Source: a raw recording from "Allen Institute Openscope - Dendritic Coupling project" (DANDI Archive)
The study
Awake, head-fixed mice, free to run on a wheel, watch a screen while a dual-beam two-photon mesoscope records two depths of a visual cortical area at once. The project asks whether coupling between apical dendrites and cell bodies depends on how well visual input matches predictions.

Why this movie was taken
It is one of many recordings, from a session with regular sequences and no violations; the excerpt was not chosen for what it shows and may be uneventful. Female mouse 647715 (Rbp4-Cre;Camk2a-tTA;Ai93, 151 days old), lateromedial visual area. Layer 5 pyramidal neurons express GCaMP6f (greyscale, brighter when calcium rises with activity). Left: nominal depth 33 µm, aimed at apical dendrites. Right: 340 µm, aimed at cell bodies. A bright cell can ghost at the same spot in the other panel. Blank screen 0 to 9.8 s; then Gabor sequences to 50.1 s (four 0.3 s images, then 0.3 s blank, repeating every 1.5 s). Recorded running speed is about zero throughout. 160 frames, each averaging 3 raw frames taken at 9.5 Hz (about 0.3 s per frame), so faster changes are blurred. Motion-corrected and denoised by the authors; contrast fixed but set separately per panel, gamma 0.7. Scale not recorded; the picture may be rotated or mirrored.

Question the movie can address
What does calcium activity do in each plane during blank screen and regular Gabor sequences, and is there any relation between the planes?

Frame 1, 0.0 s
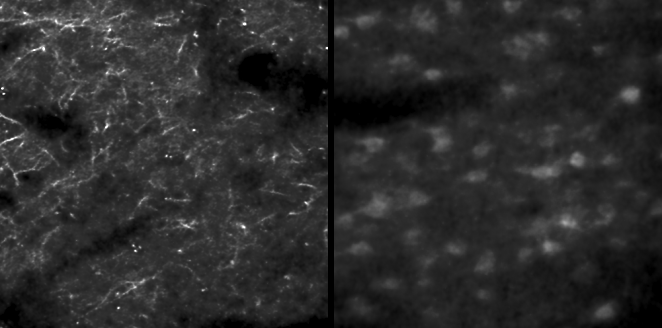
Layer 5 pyramidal neurons span the cortical depth, with cell bodies deep and an apical dendrite that climbs to branch as a tuft near the surface. In other work, tufts in layer 1 receive much of the feedback from higher areas, while basal and perisomatic dendrites receive more local and feedforward drive. Spikes can travel back up the trunk, and strong tuft input can trigger dendritic calcium spikes that promote bursting, so the two compartments can be coupled or fairly independent. The experiment tests whether that coupling depends on how predictable the visual input is, beginning here with a blank screen and a mouse that is not running.

GCaMP6f reports calcium in both planes. At 33 µm, thin, beaded dendritic segments cross a dim mesh of finer processes, and unlabelled gaps are probably surface blood vessels. At 340 µm, scattered somata sit in diffuse neuropil beside a dark band, probably another vessel. Most somata are dim, and a few are brighter, including a compact one and a pair lower in the close-up. One frame cannot separate recent spiking from high indicator expression or resting calcium, so this is only a baseline. No tuft can yet be assigned to a soma.

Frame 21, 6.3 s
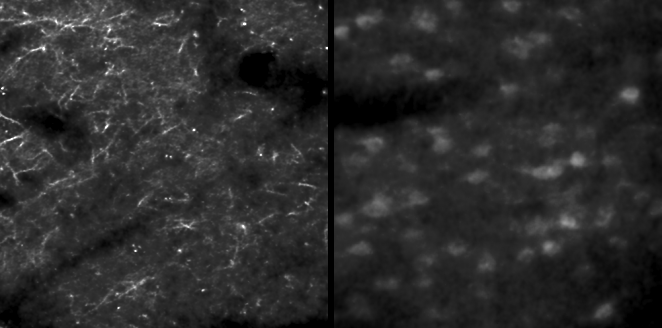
Individual layer 5 neurons fire sparsely and at different times while the screen is blank, so this activity is spontaneous and not driven by the Gabors, which have not yet appeared. A small soma that was dim at the start brightens around 2.2 s and is dim again about a second later. Near 5.4 s the elongated cell of the pair brightens, most strongly at its rounded end, and by 6.3 s it is almost back to baseline. The rounded end is probably the cell body and the fainter tail a proximal dendrite, though two overlapping cells are possible. A rise and fall this brief fits a short spike burst followed by calcium clearance.

Its compact partner and the other bright soma stay steady, so their brightness probably reflects indicator level or resting calcium. The tufts show only scattered small fluctuations, with no obvious branch-wide event accompanying either somatic transient. That does not show uncoupling, because the tufts of these cells may lie outside the imaged plane.

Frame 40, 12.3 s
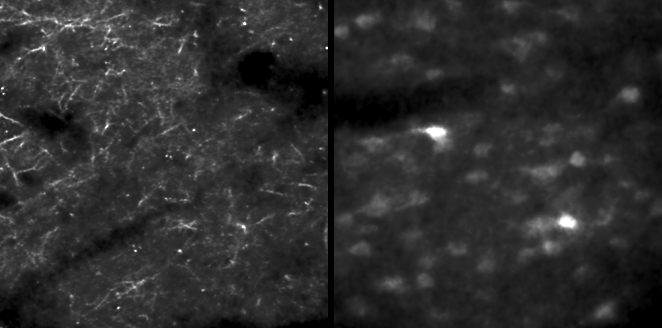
Two layer 5 neurons fire strongly about 2.5 s after the Gabors begin, just after a brief event in the tufts, while most somata around them stay near baseline. Both somata are still dim at 11.7 s, begin to rise at 12.0 s and are very bright by 12.3 s, late in the second sequence, so each probably fired a burst of spikes. Beside the vessel, the small upper cell of an overlapping pair lights up along with a thin process, probably a proximal dendrite, while the larger soma below it changes little. The other is a compact soma that was already moderately bright.

The first sequence drives no large population response: the compact soma beside the elongated cell rises weakly at 10.4 s and the diffuse neuropil brightens slightly. The two bursting cells could share a preference for a Gabor, but a single event cannot exclude spontaneous firing, which also occurred on the blank screen.

In the shallow plane, two neighbouring short segments start to brighten at 11.3 s, peak at 11.7 s and are mostly dim at 12.0 s. They precede the somatic bursts rather than accompany them, and neither cell's tuft has been identified, so coupling remains untested.

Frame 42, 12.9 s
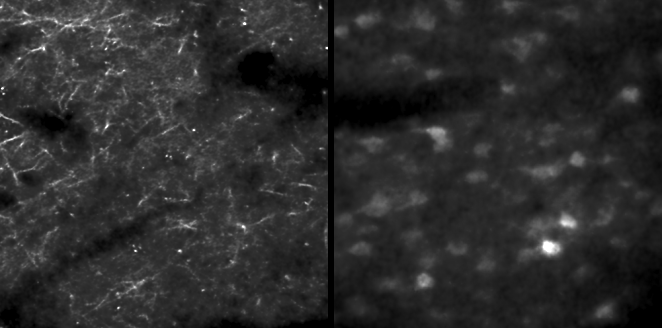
Activity passes from one small set of layer 5 neurons to another within about half a second, rather than rising together across the population. The upper cell beside the vessel and the compact soma are already fading by 12.6 s and are dimmer still at 12.9 s, which fits their bursts ending while calcium is cleared and GCaMP6f unbinds. Meanwhile the compact soma's close neighbour brightens and is still climbing at 12.9 s, so it probably kept firing. A fourth soma, farther away, lights up by 12.6 s and then dips slightly; its dimmer centre suggests a nucleus that excludes the indicator.

This staggering spans the end of the second sequence, its blank and the start of the third. Different cells might prefer different Gabors or the offset, but spontaneous firing is as likely until the order repeats. The tufts show no clear branch-wide change alongside these four somatic events.

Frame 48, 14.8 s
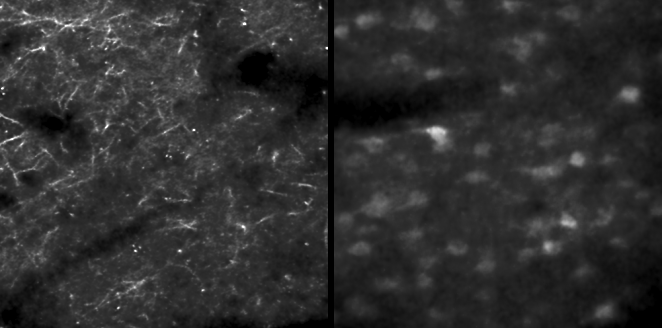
A dendritic tuft now shows the most widespread calcium event so far. Three separate segments near one side of the shallow field brighten together at 13.2 s, peak at 13.6 s and are largely dim again by 13.9 s, while neighbouring branches and vessel gaps hold steady. Moving in step, they are probably branches of one neuron's tuft, driven by a back-propagating burst or a dendritic calcium spike; calcium alone cannot say which.

No soma in the deep plane brightens with them. The cells active at 12.9 s are all decaying, the most active one over more than a second and the one with the dim centre faster. The parent soma may simply lie outside this field or depth, so this does not show uncoupling.

By 14.8 s the upper cell beside the vessel fires again with its thin process, about half a second into the fourth sequence. It stayed quiet through the third, so it does not respond to every sequence, and two events cannot establish visual drive.

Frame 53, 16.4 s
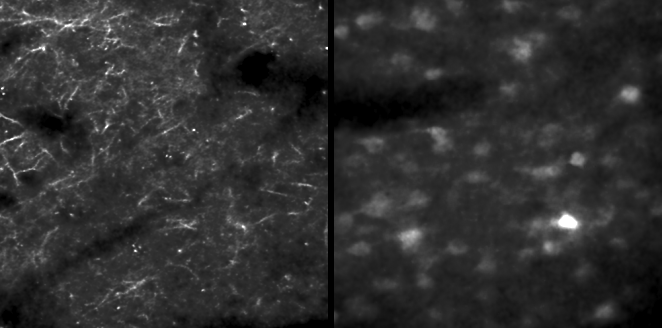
A calcium event now sweeps a thick-branched tuft. Branches meeting at a bright node, probably where an apical dendrite divides, are quiet at 15.1 s, very bright at 15.4 and 15.8 s, mostly dim by 16.1 s and near baseline by 16.4 s. Neighbouring branches barely change, so one neuron's back-propagated burst or dendritic calcium spike is likely.

The deep plane offers a candidate partner: a large soma with a dim centre, at roughly the same lateral position, is rising by 15.8 s and peaks at 16.1 s. It peaks as the tuft fades, which argues against a ghost, but a spike crosses the dendrite in milliseconds. Slow somatic calcium might explain part of the lag, yet one near-coincidence cannot show they are the same cell.

As the fifth sequence begins, other somata fire in turn: a compact cell climbs steeply through 16.4 s, one small soma peaks at 16.1 s, and another lights up at 16.4 s. The cell beside the vessel decays. This clustering could be visual drive, but needs repetition.

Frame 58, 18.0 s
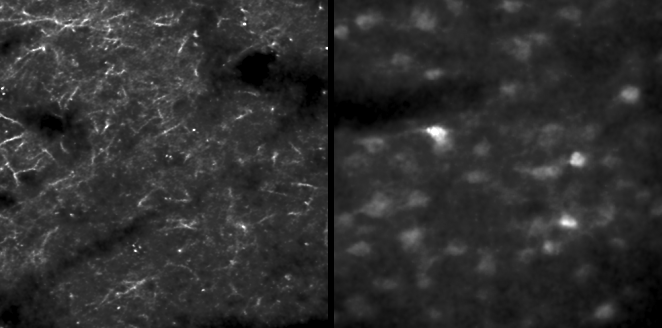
The cell beside the vessel fires again in the sixth sequence while the neurons recruited earlier wind down. Its upper soma and thin process start to brighten by 17.7 s, about 0.4 s after that sequence begins, and are very bright by 18.0 s. It has now fired in the second, fourth and sixth sequences and not visibly in the others, each time peaking 0.7 to 1.0 s after the sequence began. That repeated timing strengthens the case for visual drive, but identical sequences would not by themselves produce alternation. Recovery from adaptation over about 3 s could, and so could response failures from one sequence to the next.

The small soma that lit up at 16.4 s peaks at 16.7 s and has fallen below half of that rise by 17.3 s, as expected after a short burst. The bright compact cell falls more slowly and is still raised at 18.0 s, so it probably had a larger calcium load or kept firing. Another small round soma brightens at 18.0 s.

The tufts show no branch-wide event, even as the vessel-side cell fires, so its tuft is either quiet or outside this plane.

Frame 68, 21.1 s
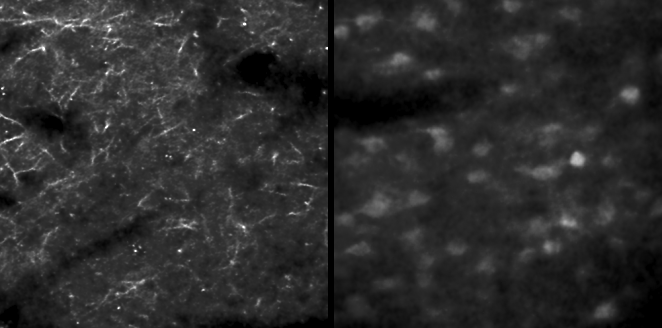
Another layer 5 neuron fires a strong burst while the vessel-side cell falls silent and breaks its apparent rhythm. A compact soma beside an elongated cell starts to rise at 18.0 s, about 0.7 s into the sixth sequence, and is intensely bright by 18.3 s. It then dims gradually until 21.1 s, probably a large calcium load being cleared. The vessel-side cell decays by about 19 s and is still dim 0.8 s into the eighth sequence, when strict alternation predicted firing. So it misses some sequences, even if it is visually driven.

Tuft events are briefer. At 18.3 s forked branches at one side of the field and several separate segments towards the round vessel brighten, and all are mostly dim by 18.9 s. At 19.5 s another set fires: a fork beside the dark vessel, a short hook, a side branch and a thick curved dendrite brighten together and fade through 19.9 s, so they probably belong to one tuft. A dim soma near the compact cell rises slightly in the same frame, though far away laterally. The 18.3 s branches coincide with the compact soma, but their wide separation suggests several neurons. A faint blob directly above that soma is probably its ghost.

At 21.1 s a quiet soma across the vessel brightens modestly.

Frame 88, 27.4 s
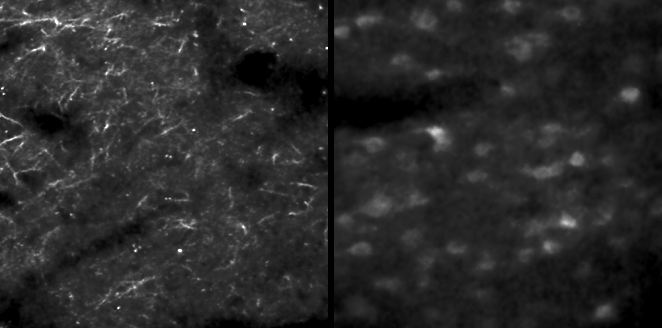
Layer 5 tufts and somata keep firing in brief, staggered events. At 22.1 s, 0.3 s into the ninth sequence, a dendritic fragment and a neighbouring node with its descending branch become very bright, and segments at the field's edge brighten less. All are dim by 23.3 s. The neighbours are probably one tuft; no imaged soma clearly joins them. The vessel-side cell rises modestly at 22.4 s, about 0.6 s into the same sequence, so it is not confined to even-numbered ones.

At 23.3 s a short tuft segment brightens while a triangular soma and a broad patch, perhaps two overlapping cells, fire in the deep plane. Lateral positions do not match closely, so the coincidence is weak evidence of a pairing.

By 24.0 s a moderately bright compact soma fires intensely, then dims over about 3 s, slower than GCaMP6f's decay after a brief burst, so it probably carried a large load or kept spiking. No tuft event is visible then.

The vessel-side cell bursts strongly at 26.8 to 27.1 s, in the twelfth sequence, and is fading by 27.4 s. At 27.1 s a thick dendrite ending at a branch point becomes very bright and is nearly dim one frame later. It could belong to this cell, but the two lie well apart laterally and earlier bursts had no such partner.

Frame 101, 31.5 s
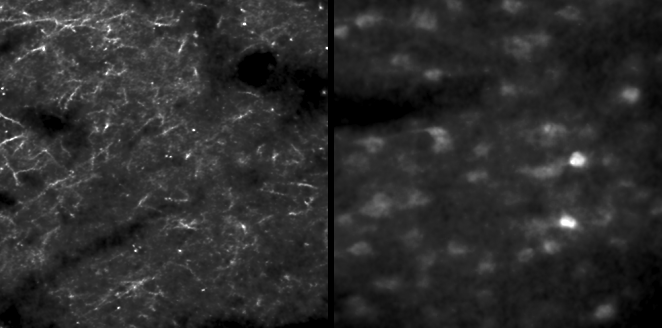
Two compact layer 5 neurons fire strongly but out of step. The soma beside the elongated cell stays at its usual moderate level until 29.6 s, flares by 30.3 s, dims by 30.9 s and flares again at 31.5 s, so calcium probably cleared between two separate bursts. Both rises begin about 0.6 to 0.7 s into a sequence, as its burst at 18.0 s did, which fits drive by one part of the sequence. The other soma, lower in the same group, stays dimmer than its neighbour at 30.3 s, then becomes intensely bright by 30.9 s and is only starting to fall at 31.5 s. Its rise spans the end of the fourteenth sequence, the blank and the next onset, so it cannot be tied to one image. A soma near the first pair brightens modestly at 31.5 s.

The vessel-side cell fades by 28.7 s, then rises more weakly from 29.6 s and peaks at 29.9 s, about 0.6 s into the fourteenth sequence. Its timing within a sequence is consistent, but it skips many sequences.

Short tuft segments flicker in succession from 30.3 s, one of them at 30.9 s with the lower soma. That segment also flashed at 11.7 s, just before this soma's first burst, yet stayed quiet during its other bursts and lies far from it laterally, so the pairing is weak.

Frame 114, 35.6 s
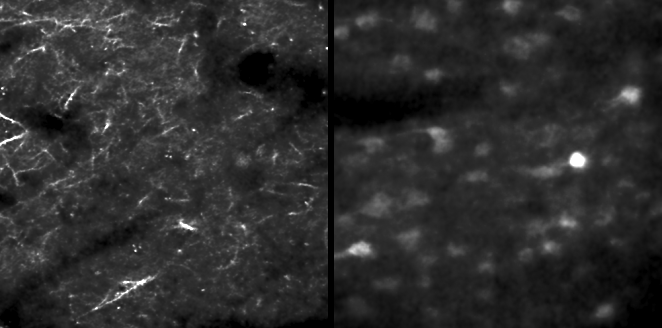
One compact layer 5 neuron keeps its calcium high for over 3 s while others fire briefly. The soma beside the elongated cell is brightest around 32 s, dips by 33.4 to 33.7 s and recovers by 34.4 s, so repeated bursts probably reload it before calcium clears. Its lower neighbour is already fading by 32.2 s.

The vessel-side upper cell and its process rise by 32.8 s, about 0.5 s into the sixteenth sequence, peak around 33.1 to 33.4 s and are well down by 34.4 s. The response falls in the same part of the sequence as before, which fits unreliable visual drive. A soma at the field's edge flashes at 34.4 s.

The thick dendrite that flared at 27.1 s does so again, bright by 33.1 s, peaking at 33.4 s and fading from 33.7 s. Both times the vessel-side cell was bursting, so the two could be linked, though they lie apart and the cell also bursts without it. At 35.6 s, early in the eighteenth sequence, several separated segments brighten together, probably on multiple tufts. Two somata with short processes are bright too: one peaked at 35.3 s and is already fading, while the other, near the field's edge, is starting to rise. Shared input could explain this clustering across depths, but one coincidence establishes neither visual drive nor soma–tuft pairs.

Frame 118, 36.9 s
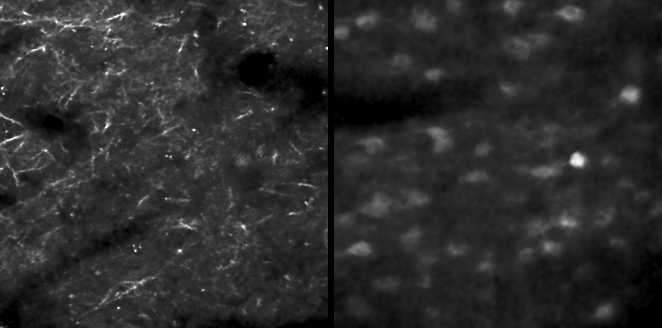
The clustered activity of the eighteenth sequence winds down, and the two depths clear calcium at different speeds. The lower diagonal tuft branches are already dimmer by 35.9 s. The tuft at the field's edge and a segment near the vessel hold until about then, then drop sharply by 36.3 s, so these tufts probably did not share one event. Thin dendrites can clear calcium quickly because they have much membrane for their volume. The edge soma with forked processes rises with these branches, peaks at 35.9 s and fades more slowly, its processes dimming first. It is a possible partner, though far from them laterally. The compact soma falls visibly only after 36.3 s, though display saturation hides its true peak.

The vessel-side upper cell and its process rise weakly near 35.9 s, about 0.6 s into the sequence, as in its earlier events. Another soma flashes then, and a dim-centred soma brightens from 36.3 s. A single shallow spot, perhaps a dendrite in cross-section, brightens at 36.3–36.6 s. No new population-wide rise is visible at 36.9 s, but the nineteenth sequence has barely begun.

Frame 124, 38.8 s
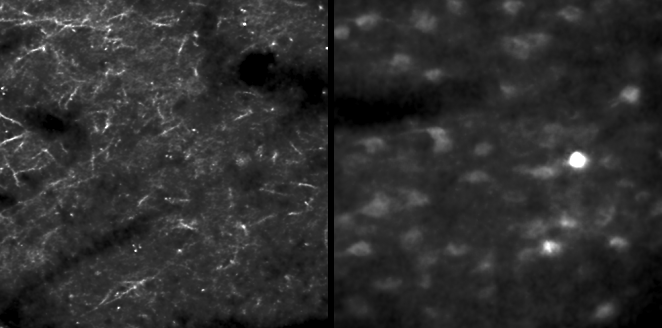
The vessel-side neuron fires in another odd-numbered sequence, so parity does not explain its firing, but its timing within the sequence holds. Its upper cell begins rising at 37.2 s, peaks at 37.5 s, about 0.7 s into the nineteenth sequence, and is near baseline by 38.1 s. It is still quiet at 38.8 s, in the twentieth. A visual response that often fails fits better than bursts at random times.

The compact soma beside the elongated cell reverses its decay from 37.5 s, swells in brightness at 37.8 s, eases slightly and strengthens again at 38.8 s. Further bursts are probably reloading its calcium, and these rises again start 0.5 to 0.7 s into a sequence, although saturation hides their size. At 38.8 s, about 0.5 s into the twentieth sequence, a soma in the group below brightens abruptly and two distant somata rise modestly, while most cells stay flat.

In the shallow plane, one short segment flashes at 37.2 s. At 38.1–38.5 s a spot beside the round vessel flares together with three separate short segments, the same sites that fired together at 18.3 s. They probably belong to one tuft and fade as the new somata rise, so no parent soma is identified.

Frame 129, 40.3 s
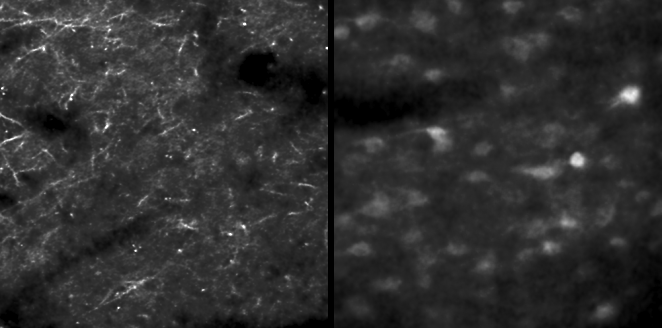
The layer 5 population hands activity to a new set of neurons as the twenty-first sequence begins. The compact soma finally decays without interruption from about 39.1 s to 40.3 s, so its reloading bursts have probably stopped and calcium is being cleared. The lower-group soma is already fading at 39.1 s, while a neighbour across the group peaks then and is nearly dim by 40.0 s, as after a short burst.

The elongated cell and its tapering process brighten at 40.0 s while the compact soma beside it fades, supporting two independently firing cells. By 40.3 s, about 0.5 s into the sequence, the edge soma and its forked processes and the vessel-side upper cell are bright. Both also rose early in the eighteenth sequence, so shared visual or internal input is likely, though many identical sequences lack this pairing.

The tufts show only small events. The segment near the vessel that fired at 35.6–35.9 s brightens again at 40.0–40.3 s, and the lower diagonal branches rise faintly, both in step with the edge soma as before. Their repeat makes that soma a candidate partner, but input shared at this point in the sequence could also align them.

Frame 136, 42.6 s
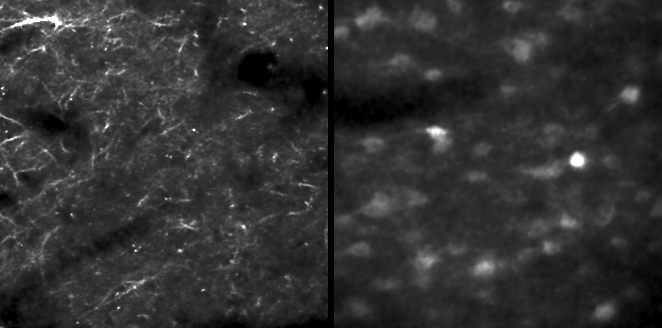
Two layer 5 neurons burst together in the twenty-second sequence, and as it ends a tuft fires and a new set of somata joins in. The vessel-side upper cell fades to 41.0 s and recovers slightly by 41.6 s. It flares with its process at 41.9 s, about 0.6 s into the sequence, and is falling by 42.6 s. The compact soma decays until 41.6 s, jumps at 41.9 s and stays very bright, so new spiking probably reloaded its calcium. Both cells keep to their usual part of the sequence, so visual drive could align them, although each skips many sequences. The edge soma and elongated cell keep decaying.

At 42.6 s, near the start of the blank, a thick dendrite and its branch point become intensely bright within one frame, probably through a back-propagated burst or a dendritic calcium spike. Two lower somata and one across the vessel rise too. Another soma roughly beneath the dendrite brightens modestly. The same dendrite fired at 27.1 and 33.4 s without this soma, which argues against both a ghost and a reliable pair. All three events came during or just after a vessel-side burst, but that cell often bursts without it, so this link is also weak.

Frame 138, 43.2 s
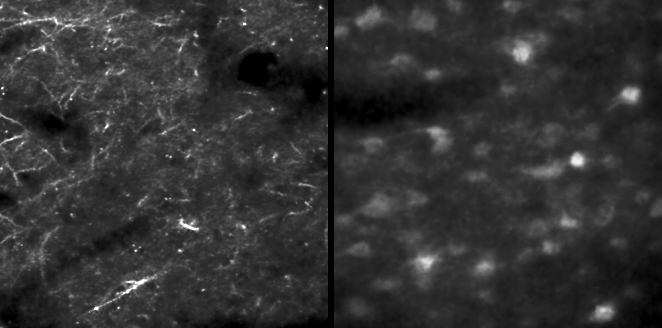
Calcium activity moves to a different part of the shallow plane as the twenty-third sequence begins. The thick dendrite stays bright to 42.9 s and is mostly dim by 43.2 s. The soma roughly beneath it peaks at 42.9 s and dims more slowly, so a simple ghost explains its brightness poorly, though its link to the dendrite remains unproven. By 43.2 s, about 0.4 s into the sequence, the lower diagonal branches and a separate short segment brighten abruptly together, just as they did at 35.6 s. They may share one tuft, or shared input may have reached two.

In the deep plane, the triangular soma and its neighbour peak at 42.9 s, before those branches, and then ease. Neither was bright when the same branches fired at 35.6 s, so they are poor candidates for the parent. The edge soma with forked processes fits better: it starts rising at 43.2 s with the branches, as it did at 35.6 s, though it lies far from them laterally. The soma across the vessel and another far below it are also brighter by 43.2 s, while the compact soma and vessel-side cell fade. Onset drive is possible, but some somata began rising before the sequence started.

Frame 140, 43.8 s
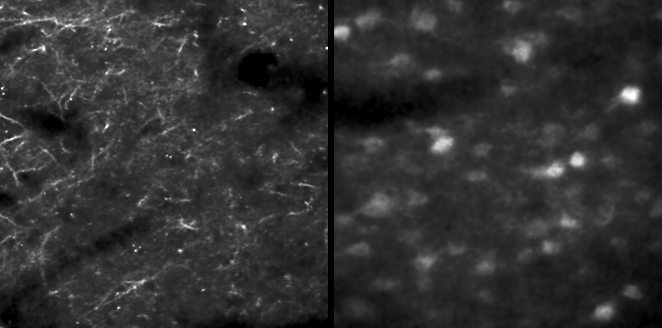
The two overlapping cells beside the vessel now prove separable: the larger lower soma, which has barely changed in earlier notes, fires on its own. It is dim at 43.5 s and bright by 43.8 s, about 1 s into the twenty-third sequence, while the upper cell and its process keep fading. The elongated cell brightens at 43.5 s, mainly at its rounded end, supporting that end as the soma and the tail as a process. The edge soma strengthens at the same time and both stay bright, whereas a cell at the opposite edge and a small soma near the bottom rise only by 43.8 s. Such staggered recruitment fits individual bursts better than one shared onset response.

The recent tuft events wind down. The diagonal branches are dimmer by 43.5 s and near baseline by 43.8 s; the short segment stays brighter slightly longer, so they may not belong to one tuft. The triangular soma and its neighbour decay too, but no new branch-wide event accompanies the newly active somata.

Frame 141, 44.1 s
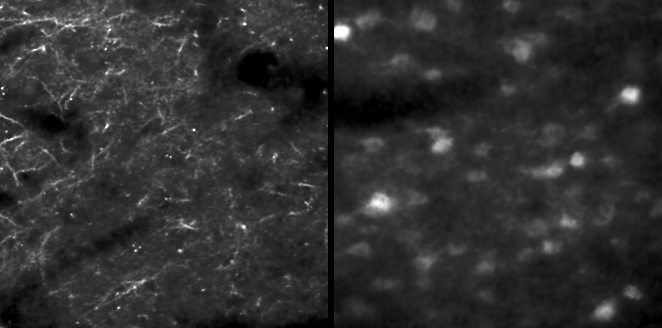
One large layer 5 neuron fires strongly as the twenty-third sequence ends, while cells recruited moments earlier are already clearing calcium. This soma, on the same side of the vessel as the overlapping pair but farther off, goes from moderately bright to intense within one averaged frame, so it probably fired a burst. The cell at the field's edge that rose at 43.8 s climbs further and now saturates, consistent with continued spiking or GCaMP6f still rising.

The larger soma of the vessel-side pair dims after its single bright frame, and the rounded end of the elongated cell falls back towards the level of its process. Both fit short bursts. The soma with forked processes fades only gradually from its 43.5 s peak, so it probably carries more calcium or keeps spiking at a lower rate. Firing this staggered, near the sequence's end, favours individual bursts over a shared offset response, though offset drive in single cells remains possible.

The tufts barely change, and no branch brightens above the newly firing soma. That argues against ghosting, but its tuft may lie outside the plane.

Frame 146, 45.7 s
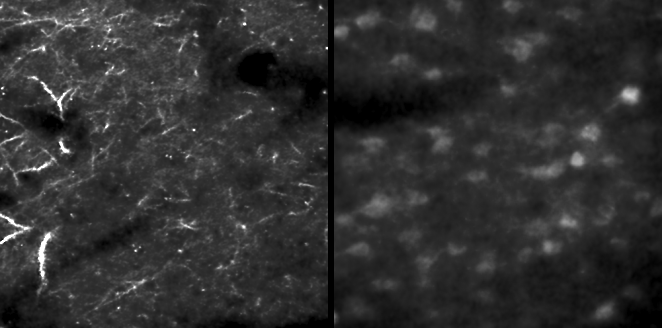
The shallow plane shows its strongest and widest dendritic event so far, at the end of the twenty-fourth sequence. Forked branches beside the dark vessel, a short hook across it, a side branch, a fork at the field's edge and a thick curved dendrite start rising at 45.4 s, during the last image, and are intense by 45.7 s, in the blank. The fork by the vessel, hook, side branch and curved dendrite also fired together, more weakly, at 19.5 s. That repeat, with intervening branches quiet, fits one large tuft weaving through the plane. A dendritic calcium spike or back-propagated burst could produce this all-branch calcium rise. In V1 layer 5 neurons, tuft transients are mostly widespread and highly correlated across branches (PMC6974354).

Below, most cells are clearing calcium. The large soma fades by 44.8 s and the opposite-edge cell by about 45.1 s, when a dim-centred soma flashes briefly. The soma with forked processes stays bright. One soma beside the compact cell brightens at 45.7 s with the tuft. It also rose slightly with the same branches at 19.5 s, so it is a real candidate parent, although it lies about two-thirds of the field away laterally. That would need a slanted apical path or a tilted imaging axis.

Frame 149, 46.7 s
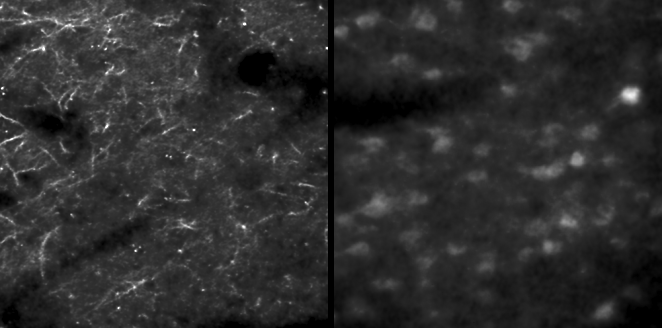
The large tuft clears its calcium almost as synchronously as it gained it, which strengthens the case for one neuron's dendritic spike or back-propagated burst, though synchronous tufts remain possible. The forks, hook, side branch and thick curved dendrite stay bright to 46.0 s, then drop steeply by 46.3 s and are near baseline by 46.7 s. Display saturation may exaggerate how sudden the fall is. A thin branch beside the upper fork is brightest at 46.3 s, after the tuft has dimmed, so it probably belongs to another cell or had its own local event.

Below, the soma beside the compact cell peaks at 46.0 s and fades by 46.7 s, close to the tuft's timing as at 19.5 s, so the pair remains plausible despite the lateral separation. The edge soma with forked processes rises from 46.0 s, peaks at 46.3 s and then declines slowly, probably after renewed spiking. It moves with the thin branch beside the fork, which also brightened with it at 35.9 and 40.3 s. Shared input early in the sequence could align them too, since this is again the start of a sequence, the twenty-fifth. Most other somata stay flat.

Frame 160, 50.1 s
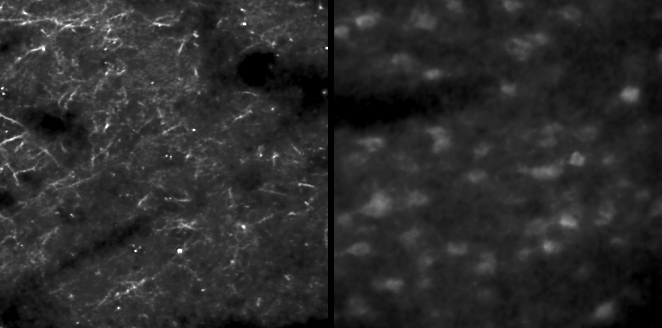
Layer 5 activity returns to sparse, brief events. One soma in the group below the vessel brightens by 47.9 s, about 0.6 s into the twenty-sixth sequence, and is near baseline by 48.5 s. A larger soma in that group and a small one below it then brighten together at 49.5 s, about 0.7 s into the twenty-seventh. The larger fades almost completely by 50.1 s, while the small one stays slightly raised. Each rise fits a short burst, and shared input could explain the pair. The edge soma declines from its 46.3 s peak over almost 3 s, so it probably carried a large calcium load.

In the tufts, a short edge segment and a separate spot flash at 47.3 s. A thick segment brightens at 47.6 s, joined at 47.9 s by short segments scattered across the plane, probably on several tufts. Another spot is bright at 50.1 s.

Across the recording large bursts look unreliable, but activity is not free of the stimulus. On average, the diffuse neuropil in both planes rises through roughly the first 0.6 s of a sequence and falls through the last images and the blank. The vessel-side cell peaked 11 times, always 0.5 to 1.0 s after an onset. No soma–tuft pair has been proved.

